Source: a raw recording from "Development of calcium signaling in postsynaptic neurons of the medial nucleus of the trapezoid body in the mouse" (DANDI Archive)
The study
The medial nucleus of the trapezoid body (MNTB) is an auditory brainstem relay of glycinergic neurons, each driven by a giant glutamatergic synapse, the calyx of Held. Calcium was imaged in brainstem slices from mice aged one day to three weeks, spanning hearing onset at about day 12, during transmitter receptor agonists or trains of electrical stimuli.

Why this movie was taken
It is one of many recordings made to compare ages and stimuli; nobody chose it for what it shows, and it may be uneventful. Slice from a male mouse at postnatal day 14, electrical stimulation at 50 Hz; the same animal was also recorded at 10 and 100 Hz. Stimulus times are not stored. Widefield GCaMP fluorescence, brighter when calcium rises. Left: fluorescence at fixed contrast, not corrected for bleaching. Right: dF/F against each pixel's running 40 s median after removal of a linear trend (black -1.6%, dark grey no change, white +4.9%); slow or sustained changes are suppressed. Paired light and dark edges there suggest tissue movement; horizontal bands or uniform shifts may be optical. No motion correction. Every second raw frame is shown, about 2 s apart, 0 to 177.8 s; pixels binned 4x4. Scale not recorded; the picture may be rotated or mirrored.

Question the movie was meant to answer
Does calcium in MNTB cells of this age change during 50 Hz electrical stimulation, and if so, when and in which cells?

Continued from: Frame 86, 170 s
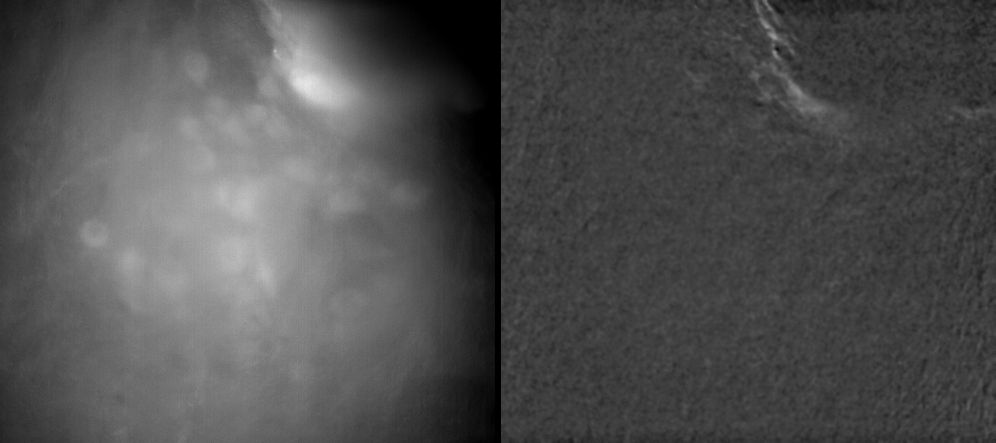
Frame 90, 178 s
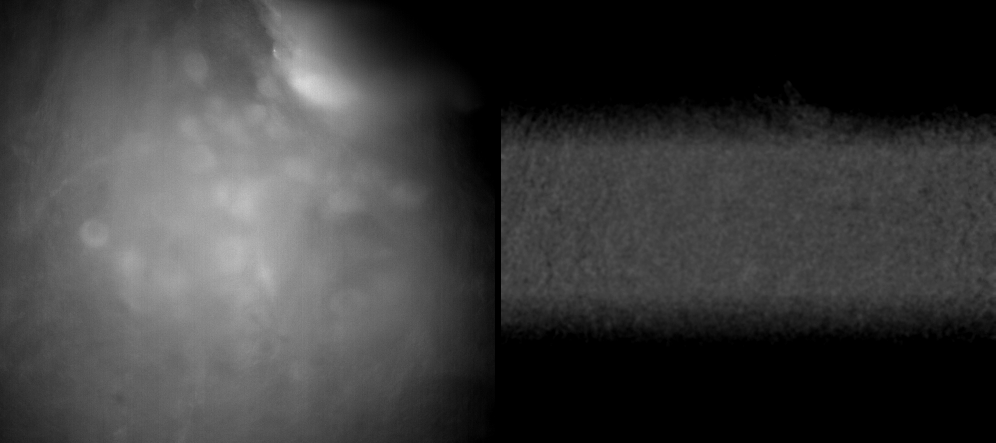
The MNTB neurons end the recording without a detectable calcium response. The central somata stay level with their neuropil throughout, and the outer ones are equally flat at 174 and 176 s. They can't be read at 172 or 178 s, when both outer areas darken along straight borders, probably optically: the loss and recovery within 2 s spans cells and the cell-free area alike.

The border of the bright patch stays bright at 174 and 176 s, still as paired light and dark lines, while the streak by the cell-free area flips from bright to dark. Tissue displaced from its earlier position explains this better than active fibres.

Across the movie, the only probable calcium response is the rise in the edge tissue, which began between 58 and 60 s, peaked at 62 to 64 s and cleared by about 80 s while that tissue stayed in place. No resolved soma rose above its neuropil with it. Unrecruited axons, strong buffering and clearance at this age, or brief or sustained signals missed by the sampling and running median could all explain the silent somata, so it doesn't show that the calyces failed to drive these cells.

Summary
MNTB principal neurons receive calyx of Held synapses that, in other work, follow 50 Hz trains reliably. Calcium enters through voltage-gated channels and glutamate receptors, and is then buffered and cleared. In this day-14 slice the one probable response is in tissue at the field's edge. It begins between 58 and 60 s, peaks at 62 to 64 s at about 2 to 3%, reaches about 4% in a compact spot half a soma wide, and clears by about 80 s. The rise grades down to about 0.5% across the cluster. None of fifteen measured GCaMP-expressing somata rose above its own neuropil with it. Faint patches at 40 s and beside the small bright neuron at 122 to 128 s coincided with slice shifts.

Over the movie, fluorescence fell about 13% in central neuropil and 17% in the brightest central somata. Bleaching, focus drift or falling calcium could contribute. The slice crept until about 40 s, was steadiest from 42 to 88 s, and shifted again around 106 to 110 s, at 122 to 126 s and from about 162 s. The straight outer bands were probably optical; similar ones appear in recordings of other slices.

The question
Yes, probably, but not visibly in MNTB somata. Calcium rises once, from about 60 s, in fibres, neuropil or unresolved cells at the field's edge. Movement doesn't explain it: the texture there stays in place, although the bright patch's border shifts briefly. A lamp change would not produce so steep a gradient. Other recordings also show a single abrupt field-wide rise, at about 66 s in this animal's 100 Hz recording and near 120 s in three longer ones, which suggests a set stimulus time, but none is stored. In some of these the rise comes with movement or a bubble-like ring, so an optical or mechanical effect of stimulation remains possible. The resolved somata gave no response above roughly 0.5% relative to their neuropil. A response shared equally by soma and neuropil, a very brief one, or a sustained one could be missed. The result neither shows that calyces failed nor establishes strong buffering at this age.

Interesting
First, the edge tissue responds while the clustered somata do not, perhaps because it lies nearest the stimulus and few axons to these cells were recruited. I am fairly confident of the rise, less of its source; fibres, glia or out-of-focus neurons could all contribute. Its tail of some ten seconds is slow for a short neuronal train. Time-stamped trains at several electrode positions, then glutamate-receptor blockers or tetrodotoxin, would show whether it is synaptic or spike-dependent.

Second, the brightest central somata lose contrast gradually: the small bright neuron stands about 11% above its surroundings at 0 s, 9% at 48 s and 6% at 118 s. They may have been recovering from raised calcium, but confidence is low, because bleaching and defocus could do the same. An unstimulated recording with focus control and a calcium-insensitive red reference would separate these.

Third, the isolated neuron at the cluster's edge changes from a patchy, half-rimmed soma at 0 s to a full ring around a dimmer centre by 118 s, while bright neighbours blur. Cytosolic GCaMP excluded from the nucleus could give this, with the focal plane moving through the cells. I am fairly sure of the ring, less of its cause. Z-stacks with a nuclear dye would test it.

